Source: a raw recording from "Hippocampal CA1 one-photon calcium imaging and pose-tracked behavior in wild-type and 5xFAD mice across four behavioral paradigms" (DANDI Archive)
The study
A collection of miniscope recordings from dorsal CA1 of freely moving mice in open-field and contextual fear tasks, made for asking how cells represent place, movement, objects and context across days, genotypes and treatments.

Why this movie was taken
One of many routine recordings, not chosen for its content. A wild-type male, 7 months old, explores a round 98 cm arena with black, white and striped floor sectors, a week after a session on a striped floor. AAV-delivered GCaMP6s brightens as calcium rises; imaging is through a GRIN lens. Left: fluorescence, fixed contrast. Right: local dF/F above each pixel's 30th percentile, diffuse background removed, black 0 to white +61.5%; field-wide changes show only on the left. Pixels 2.53 µm; 169 frames, 0-59.52 s, about 0.35 s apart (7 raw frames averaged, so fast events blur), from 404 s into the session. Rigid motion correction; lossy compression; no bleaching correction. The animal is not shown. Scored: speed mostly 5-22 cm/s until about 38 s, then mostly 1-5 (up to 9 near 52 s); rearing 19.9-21.3, 27.9-28.5, 57.5-58.1 s; striped sector 12.8-15.6, white 17.1-18.8, black 18.8-21.1 and 41.8-47.2 s; centre mainly 12.6-21.2 and 37.1-52.3 s, otherwise by the wall.

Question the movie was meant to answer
Which cells change in calcium, when and where, and does this relate to movement, rearing or floor sector?

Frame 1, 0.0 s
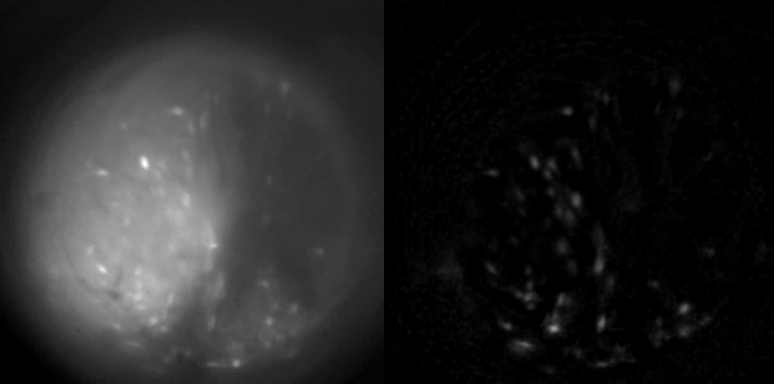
Pyramidal neurons of dorsal CA1 are the likely main source of these signals: their bodies pack into a thin layer under the GRIN lens, although the labelling described does not exclude interneurons. When a pyramidal cell fires, especially in bursts, calcium enters through voltage-gated channels and GCaMP6s brightens, then fades over roughly a second or more, so each glow reports recent spiking rather than single spikes. In other CA1 work, many of these cells are place cells, silent over most of an arena and active in a restricted region, with inhibition keeping the active set sparse. The recording asks whether cells here follow place, floor sector, running or rearing.

At the start the mouse is by the wall, in the stretch scored as mostly moving. A scattered minority of cells sits above its own baseline, mostly modestly, strongest in a few compact bodies near the lower edge of the densely fluorescent tissue and along its border with the darker zone. That zone has few active cells. It is just as dark in this mouse's session a week earlier, so it is a lasting feature of the preparation, probably weak expression, poor focus or an overlying vessel, rather than momentary silence. Some bright raw spots show only modest dF/F, so resting brightness is not activity. One frame cannot separate rising from decaying calcium.

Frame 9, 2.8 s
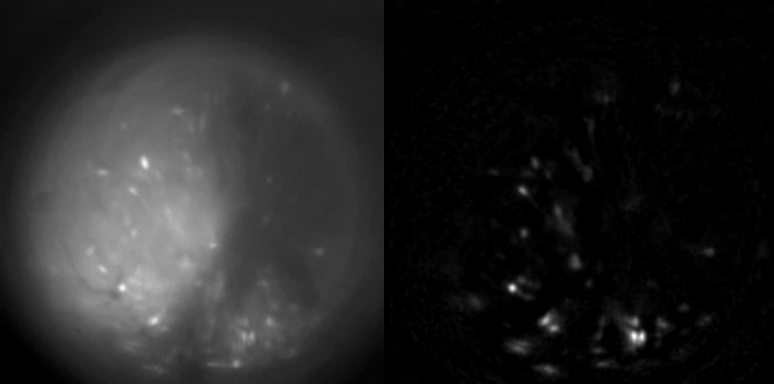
The active set is turning over within seconds as different cells fire in succession while the mouse moves along the wall. Several cells along the border fade by 1.1 s, too fast for bleaching and more like calcium clearing after earlier firing. A lower cluster strengthens from 0.4 s. By 1.1 s one compact soma lights strongly, with a process on either side. Its processes dim while the soma stays bright to 2.8 s, as expected if spikes drove calcium into dendrites, whose large surface-to-volume ratio clears it faster. Pyramidal dendrites usually run perpendicular to the layer, so these sideways processes hint at an interneuron, or at tilted tissue.

By 2.5 s a tight group beyond the border, near the lower edge, rises, just before the mouse cuts briefly into the centre (scored from 2.7 s), and it strengthens by 2.8 s, so that side contains responsive cells. The sequence would fit successive place fields, but a single pass cannot show place tuning.

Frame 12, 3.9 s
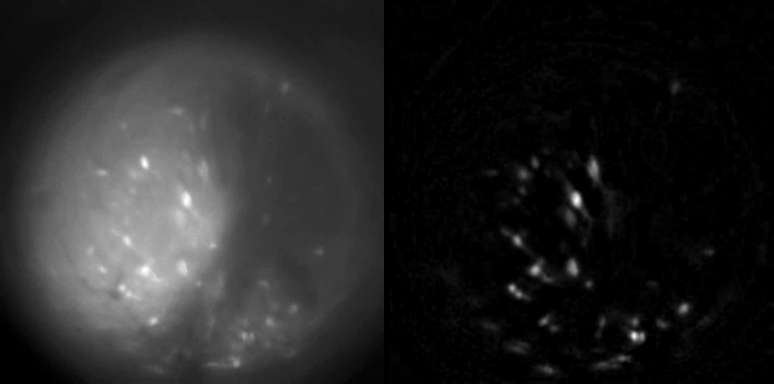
A new set of cells is firing as the mouse returns to the wall from a brief cut into the centre (2.7-3.3 s), while the group active at 2.8 s fades. One soma on the densely fluorescent side of the border climbs to a peak at 3.5 s and has already dropped by about a quarter at 3.9 s, so its firing lasted only several hundred milliseconds. By 3.9 s three others have brightened sharply within about one frame interval, two near the border and one deeper in the tissue, more like brief bursts. The lower cluster dims and the tight pair beyond the border weakens only slowly, as calcium clears or firing tapers.

The brightest newcomer lights up with a process at each end, probably dendrites invaded by spikes. Another cell, active from 3.2 s, has processes along nearly the same diagonal. This shared alignment weakens the earlier interneuron hint and favours pyramidal dendrites seen obliquely. The near-coincident onsets could reflect overlapping place fields along the exit from the centre or a shared input; one pass cannot separate them.

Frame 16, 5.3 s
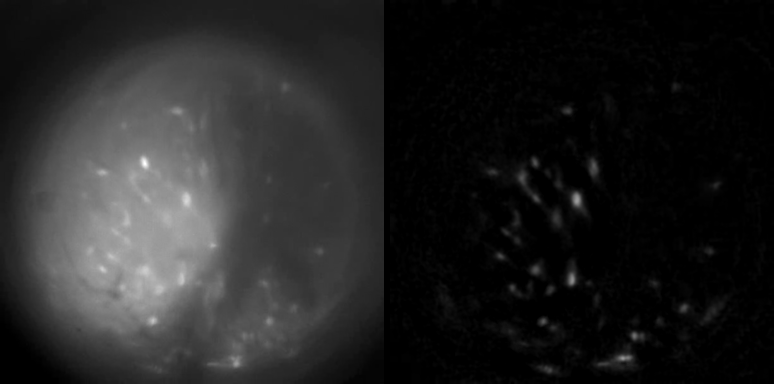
Calcium clearance now outweighs new firing: most cells lit at 3.9 s fade together over about a second, as GCaMP6s decay would predict once spiking slows or stops. The brightest border cell holds near its peak until 4.6 s, then declines, its processes dimming sooner than its soma, as seen earlier in another cell. The tight pair beyond the border keeps decaying.

New activity is weaker and scattered. An elongated source at the lower edge brightens by 4.3 s and then slowly weakens. Near the lower border, a compact body lights at one end of an already active oval one, sharply by 5.0 s, while the older glow fades; this is probably a second, overlapping cell. By 5.3 s a slender process in the dense tissue strengthens along the shared diagonal, supporting obliquely viewed dendrites. A small source within the dark zone rises too, so that zone is not wholly silent. The mouse is still by the wall, so the handover could reflect changing position, but this stretch cannot show that.

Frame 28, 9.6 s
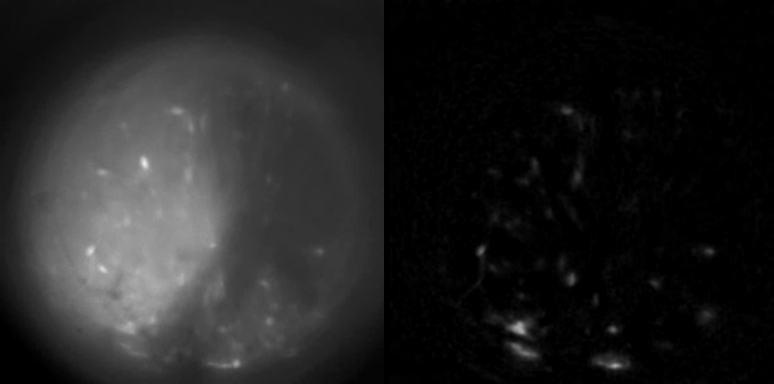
Firing passes from cells along the border to cells at the lower edge, while most cells active at 5.3 s clear their calcium. By 6.0 s a compact soma and a broader, dimmer neighbour light together at the border's lower end, stay elevated to about 7.4 s, then fade. The lower border cell is still decaying when it flares again by 6.4 s, roughly tripling within one frame interval, which implies a second burst rather than one long decay.

A diffuse patch in the outer dense tissue rises by 7.1 s and subsides; its blur suggests out-of-focus cells or dendrites. The elongated lower-edge source, nearly faded, rekindles by 8.9 s, and two neighbouring patches are strong by 9.6 s. Meanwhile a soma at the outer side of the dense tissue brightens and reveals a thin process that forks, probably a dendrite filling with calcium. It departs from the shared diagonal, so an interneuron remains possible there. The mouse runs along the wall throughout; place and other drives remain inseparable.

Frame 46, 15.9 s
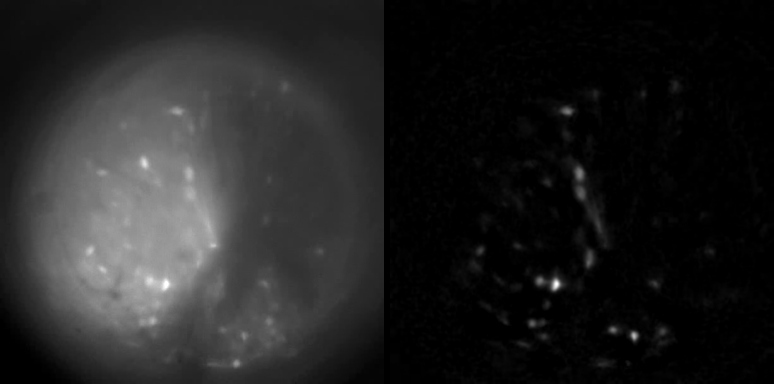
Firing shifts from the lower edge into the lower dense tissue, then to the border, as the mouse leaves the wall and crosses the striped sector. One soma there is already bright by 11.0-11.7 s, ahead of the scored entry at 12.8 s, and fades over the next few seconds. A row of neighbouring somata lights by 12.4 s, so it too leads both the centre entry (12.6 s) and the stripes. It dims over the next second as another soma just below flares at 13.1 s. The lower-edge sources fade. The timing fits place fields near that transition, but sector, centre position and running change together, and one pass cannot separate them.

A small group beyond the border stays elevated from about 11.7 to 15.9 s, implying repeated firing. The forked cell's process fades before its soma.

By 14.9 s activity is weaker and spread over many cells. At 15.6-15.9 s, as the mouse leaves the stripes but stays in the centre, several border somata light nearly together beside long parallel processes, probably dendrites, though axons are possible. A soma within the earlier row's territory flares with them, perhaps a row member firing again.

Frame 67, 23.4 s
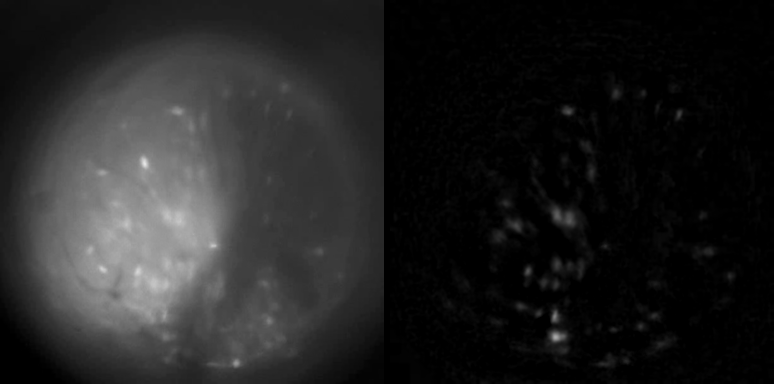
Border and lower dense cells sustain their firing through the white and black sectors, then hand over to others as the mouse returns to the wall. A lower border soma flares at 16.7-17.0 s, weakens, and flares again at 19.1 s; between these bursts an adjoining body overlaps it. A higher border soma lights by 17.4 s and decays slowly, and the soma in the row territory has two bouts, near 16.7 and 19.1 s. All remain elevated to about 20.9 s, so repeated spiking is likely. A slender body at the border's lowest end is lit only from about 17.7 to 19.8 s. The cells fade by 22.0 s, as the centre visit ends. A rear is scored at 19.9-21.3 s, but running there is among the clip's fastest, so that score is doubtful and place, sector and speed remain entangled. A lower outer cell flares at 16.7 s and has largely cleared by 18.4 s.

By 20.9 s several somata in the row territory are lit on black, but they lie slightly apart from those near stripe entry, so most are probably neighbours rather than the same cells.

By 21.6-22.0 s a source beyond the border flares briefly and a long diagonal process lights in the dense tissue. By 23.4 s two adjacent somata at its lower end are bright; the process is probably a dendrite of one. A lower-edge pair is also active.

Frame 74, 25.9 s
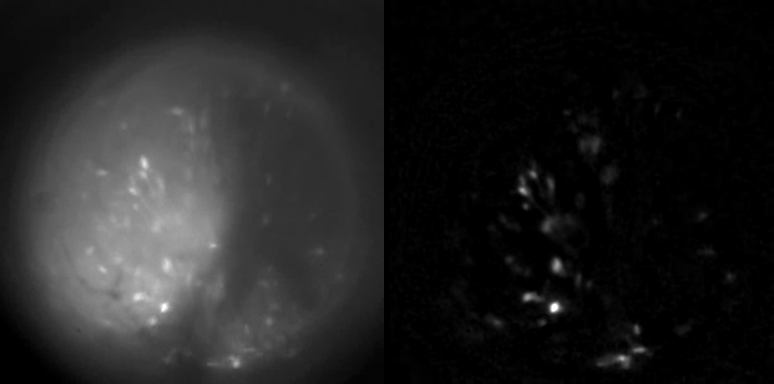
Activity hands over to a largely new set as the mouse, running fast by the wall until about 24 s, pauses there (about 1 cm/s over 24-26 s) without a scored rear. A lower border soma flares at 23.7 s; a neighbour peaks at 24.1 s and outlasts it, staying high through the pause. The lower-edge pair clears, and by 24.8 s a short elongated source and a compact soma beside it are active. The soma climbs sharply by 25.2 s and stays high to 25.9 s, so a strong burst or continued spiking is likely.

Between 24.8 and 25.5 s, four or five small bodies in the upper dense tissue brighten together, while the two adjacent somata give way to a blurred glow. A fine process joins this glow to the cluster, so some of these bodies may be dendritic segments of a deeper cell rather than separate neurons. Near the upper border, a long process fades after 24.1 s and diffuse round patches follow, probably out-of-focus somata. Beyond the border, lower-edge sources strengthen too. Firing together during a pause could reflect shared place input or the synchronous events common in CA1 at rest, but without electrical recording this pass cannot tell them apart.

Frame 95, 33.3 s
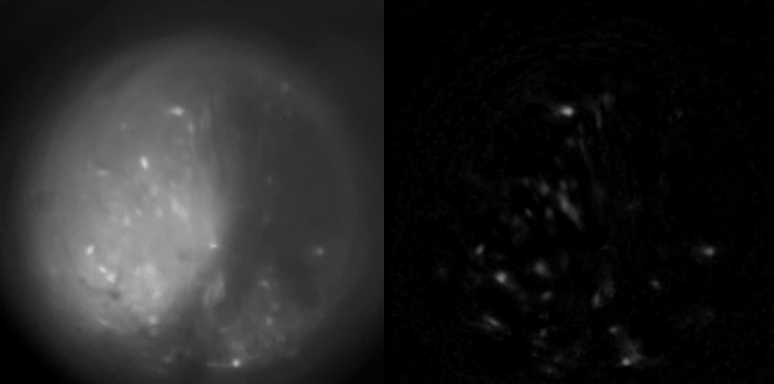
Three neighbouring somata in the lower dense tissue burst together as the mouse starts moving again after its pause, then activity becomes weaker and more scattered. One is still lit from the pause at 25.9 s; the other two jump at 26.2 s, within one frame interval, and all have dimmed strongly by 28.3 s. Two of the three already fired at 23.7-24.1 s, so this is a renewed burst. They are mostly different cells from the row lit near stripe entry and the one on black, lying roughly one soma away, so they do not test whether those cells need stripes or a centre position. Their peak, at 26.6 s, precedes the rear (27.9-28.5 s), so rearing did not start them.

The compact soma and its elongated neighbour brighten again with them at 26.2 s, then clear, as does the upper cluster. Near the lower edge another cell is lit during the rear but stays bright to 29.8 s, so one rear cannot establish tuning. A source in the dark zone remains lit from 28.3 to 33.3 s, implying repeated firing and further showing that zone is responsive.

By 29.8 s small bodies form an arc, with faint processes running toward the border, probably dendrites. By 33.3 s an upper border soma and an outer soma have brightened, continuing the turnover.

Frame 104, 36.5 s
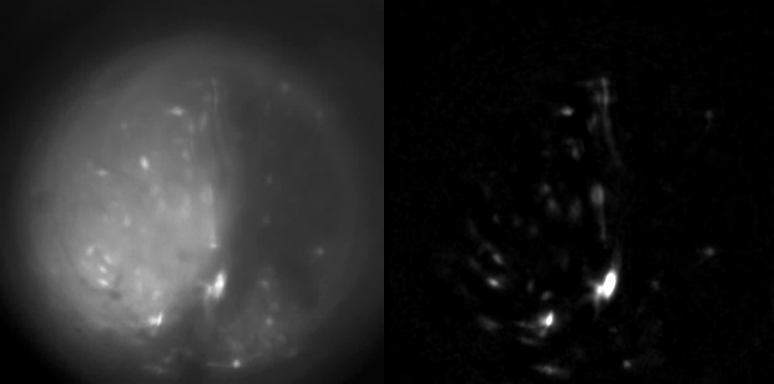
Two cell groups at the lower end of the dense tissue fire in two bouts, the second stronger, while the mouse is still by the wall. A pair of adjoining bodies at the border's lower end and a compact soma near the lower edge brighten together by 34.4 s, dim by 35.4 s and flare again by 36.1 s. The pair keeps climbing to the display ceiling at 36.5 s, so renewed bursting is likely. Their matched timing suggests shared input or overlapping place fields; the second flare precedes the scored centre visit (37.1 s), but cannot show tuning.

In the gap, two outer somata and one nearer the lower edge peak, showing that the lull is not population-wide. By 36.1 s a border soma lights with a straight process, probably a dendrite, which dims by 36.5 s.

In the dark zone, a small body and its long, thin process light at 34.4–34.7 s, then fade, revealing another GCaMP-expressing neurite there, either dendrite or axon.

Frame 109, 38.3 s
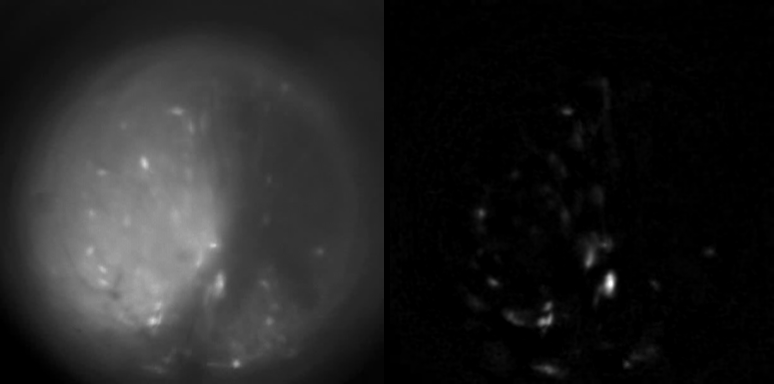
A border soma that fired through the first centre visit fires again as the mouse re-enters the centre (scored from 37.1 s), while calcium clearance dominates elsewhere. This soma, just above the fading pair, appears at 37.6 s and peaks at 37.9 s. It matches in place and outline the lower border soma that burst at 17.0 s, and it stayed dark through the stretch by the wall from about 24 s until now. A faint diagonal process extends from it into the dense tissue at the peak, probably a dendrite; both are weaker by 38.3 s. Two visits make it a candidate for a field in the centre, though the animal's path is not shown.

The pair at the border's lower end holds near the display ceiling to 36.8 s, then fades. Its fainter member and side processes dim first, and the brighter soma is still well lit at 38.3 s, as expected from slow GCaMP6s decay with little further spiking. The compact soma near the lower edge also declines, but a small body just above it lights by 37.6 s, probably a separate cell. An outer soma then brightens.

The pair's decline starts before the scored slowing near 38 s, so slowing did not trigger it.

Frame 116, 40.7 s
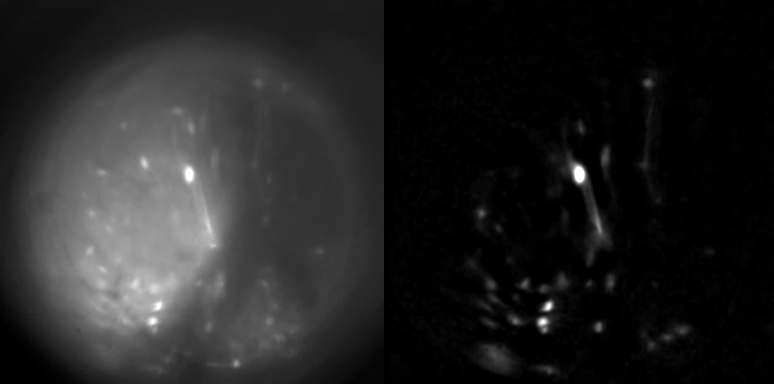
One border soma fires a very strong burst while the mouse, now in the centre, is barely moving. The cell is faintly lit at 40.0 s, reaches the display ceiling by 40.4 s and stays there at 40.7 s, so a high-frequency or complex-spike burst is likely. It is the same soma, with the same straight process, that lit more weakly at 15.9 s during the first centre visit. The process lights with it now, running down the border before spreading into a blurred end. This is probably an apical dendrite invaded by spikes, and a fainter extension leaves the soma's other side.

Meanwhile the pair below keeps clearing, while the border source above it rekindles at 39.3 s. In the dark zone, a small body and a long, thin process light by 39.0-39.7 s and persist. They lie about 150 µm from the neurite seen at 34.4 s, so this is a second labelled cell there.

By 40.7 s many small cells in the lower dense tissue, plus a group beyond the border, have also risen. Slow movement can favour synchronous ripple-associated firing in CA1, but without electrical recording shared place input remains equally possible. The burst precedes black-sector entry (41.8 s).

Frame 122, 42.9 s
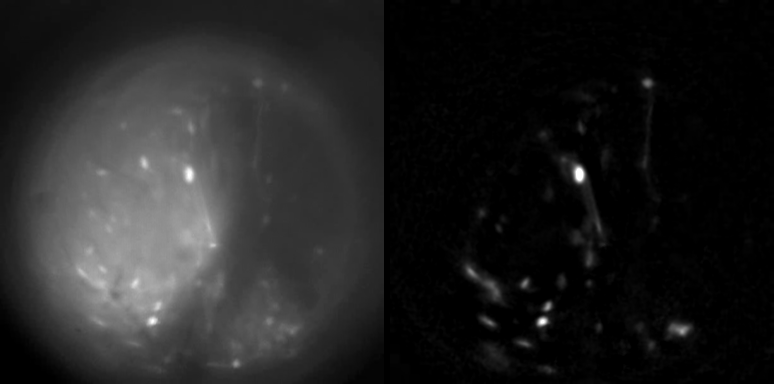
Firing recruits further cells in the lower dense tissue while the strongly bursting border soma fires again. Its peak stays at the display ceiling to 42.9 s, but the saturated area shrinks by about a third between 40.7 and 41.8 s and then expands at 42.2-42.5 s. The far end of its straight process, which had also dimmed by 41.8 s, brightens with it. Renewed spiking is therefore the simplest reading, although a diffuse patch lighting beside the process end shows that deeper, out-of-focus neighbours contribute too.

At 41.1 s two bodies flare abruptly, joined by a thin process. They then decay over about two seconds, like single bursts; the bridge may be a dendrite of one of them. An elongated streak at the outer side rises by 41.5 s and renews by 42.9 s, probably a dendrite or several overlapping cells. The group beyond the border and the dark-zone neurite remain lit.

The paired flares precede black-sector entry (41.8 s), whereas the renewed soma firing, the patch and the later streak follow it. With the mouse slow and still in the centre, floor, place and ripple-related firing remain inseparable.

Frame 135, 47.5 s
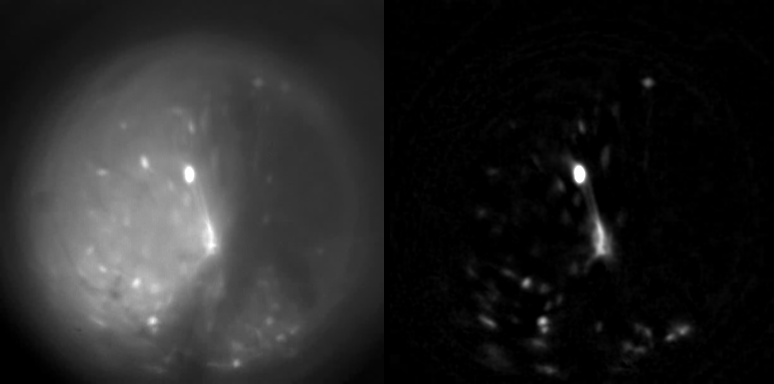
The strongly active border soma is firing in repeated bouts rather than decaying from one burst, and its process now fills with calcium most strongly at the far end. Its peak has stayed near or at the display ceiling for about 7 s, but its lit core shrinks to 43.2 s, expands abruptly at 43.9 s, subsides until about 46.1 s and grows to its largest at 47.5 s. The process follows each bout: it brightens at 43.9 s, dims by 46.1 s and flares at 47.5 s into a forked, blurred ending, brighter than the stretch nearer the soma. This could be calcium entry concentrated in distal dendritic branches, perhaps a dendritic spike, but deeper cells or crossing neurites could contribute. A border soma just below is faintly lit at 46.1-46.8 s.

In the lower dense tissue, the soma that flared at 41.1 s flares again at 43.9 s, in step with the border soma, and holds to about 45.4 s before declining. Beyond the border, several small bodies join the active group by 45.3 s, stay lit to 46.8 s and then weaken. The outer streak fades, as does the dark-zone neurite, while its small body dims but remains visible.

The border cell's activity spans black-sector entry and exit (47.2 s), so black floor alone does not explain it; the mouse stays mostly slow and in the centre throughout.

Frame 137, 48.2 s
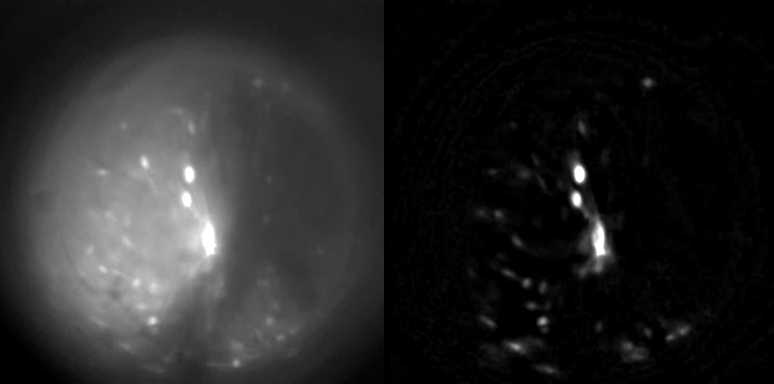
A second border soma, just below the persistently active one, begins a strong burst: it is faint at 47.5 s, clearly lit at 47.8 s and at the display ceiling by 48.2 s. By place and outline it is the cell that burst at 3.9 s while the mouse was by the wall, so it does not require the centre. Its own fine process then appears and slants toward the bright far end of the first cell's process, so dendrites of both cells may converge there, which would fit the shared alignment seen earlier.

That far end reaches the display ceiling by 47.8 s, before the second soma peaks, and its forked branches and surrounding haze spread, while the straight shaft above and the first soma's lit core ease slightly. The first soma's renewed bout came just before, so its spikes may have helped, but spikes alone would be expected to refill the shaft too. This favours local calcium entry, such as a dendritic plateau, or a separate cell lying there.

A compact source just below the far end starts to rise by 48.2 s. In the lower dense tissue, a soma dims while a patch at its lower edge rises. The second soma's burst follows black-sector exit (47.2 s), but one exit cannot show tuning.

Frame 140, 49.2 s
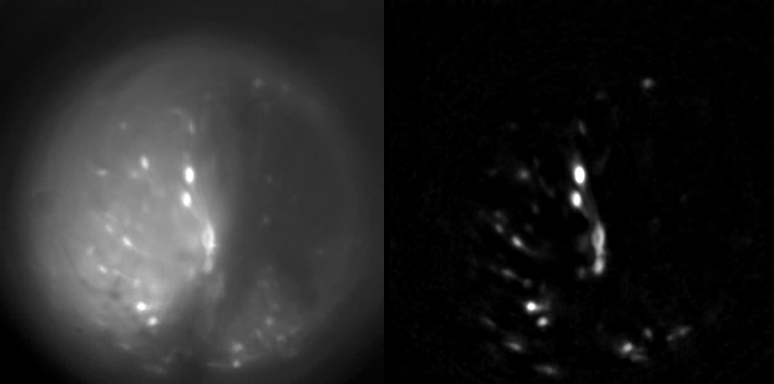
The convergence zone at the far end of the border processes loses its haze and resolves into an outline of its own, while both border somata remain at the display ceiling. By 48.9 s it is no longer saturated, and at 48.9-49.2 s it shows an oval rim around a darker centre, roughly 15 by 40 µm. Two neurites running side by side could look like this, but so could a third cell body: in healthy neurons GCaMP6 stays out of the nucleus (PMC4177405), leaving the centre dim. The rim fades no faster than a soma would, which makes a purely dendritic event less likely. A compact spot just below nears the ceiling at 48.5 s as the main zone falls, then fades slowly. It is probably another branch or a separate border cell, so the zone may not belong wholly to the two bursting somata.

In the lower dense tissue, two somata flare at 48.5 s, each with a short process, most likely from brief bursts. The one with the curved process then fades, its process dimming with it, while the other stays bright. Beyond the border, a lower-edge source strengthens by 48.9 s. The near-coincident flares fit shared input during slow movement in the centre, either place-related or ripple-related.

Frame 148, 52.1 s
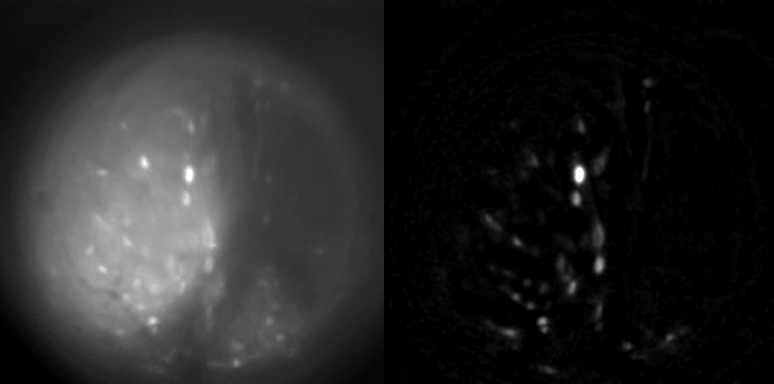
A separate border cell bursts while the first border soma's long firing begins to ease. The compact spot below the convergence zone reaches the display ceiling by 50.3 s without a matching rise in the zone, then decays over about two seconds. This favours a separate soma over a branch of the bursting pair. The second border soma, slightly dimmer at 50.0 s, recovers with it at 50.3-50.7 s, then declines to about half by 52.1 s. The zone fades at a similar pace while keeping its oval outline, as a third soma would.

The first border soma's peak stays at the ceiling, now for nearly 12 s, but its lit core shrinks steadily from about 51.4 s. Spiking has therefore probably slackened, roughly a second before the mouse leaves the centre (52.3 s). A diffuse body beside the zone rises by 49.6 s and fades, probably an out-of-focus neighbour.

In the lower dense tissue, the brightest soma declines as a lower-edge streak peaks near 50.7-51.0 s. In the dark zone, the long neurite fills from 50.3 s, probably firing again, and a small body on its course lights by 51.7 s.

By 52.1 s new sources appear between the lower dense tissue and the border, as the mouse picks up speed. Faint arcs at the lens edge suggest residual motion or a brightness shift, so the faintest new lines are uncertain.

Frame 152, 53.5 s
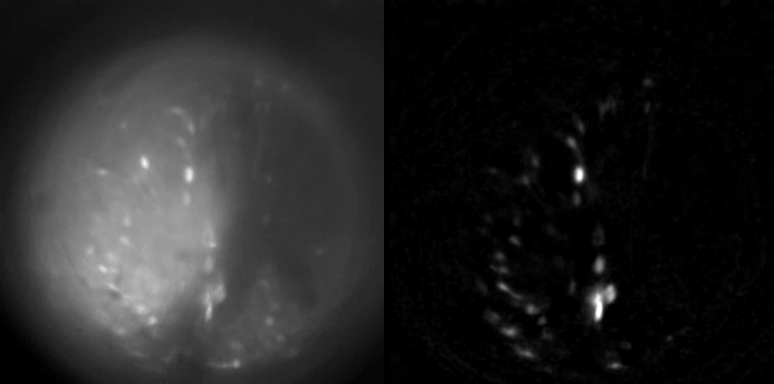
Two adjoining bodies at the border's lower end burst together just after the mouse leaves the centre (52.3 s) and while it is moving faster. The elongated one is modestly lit from 52.1 s, then reaches the display ceiling within one frame interval at 53.5 s, while its rounder neighbour brightens beside it; the surrounding haze probably includes out-of-focus dendrites. These are not the pair that flared at 36.5 s, which lay up to about 75 µm higher along the border. The elongated body matches the slender one lit around 18.4 s in the centre, and the rounder one matches the broad cell seen at 6.0 s by the wall. Neither cell is therefore tied to this exit, and their joint burst points to a shared drive at this moment rather than a known common field.

The first border soma's saturated core has nearly gone, as its firing keeps easing. Yet a curved process on its upper side brightens from 52.8 s, either a second dendrite filling or a neighbouring cell. The second soma and convergence zone keep clearing, while the compact spot rises a little again at 53.5 s.

In the lower dense tissue, activity shifts outward: a streak and several small bodies strengthen by 53.1 s as the sources nearer the border fade. Lower-edge sources beyond the border mostly dim.

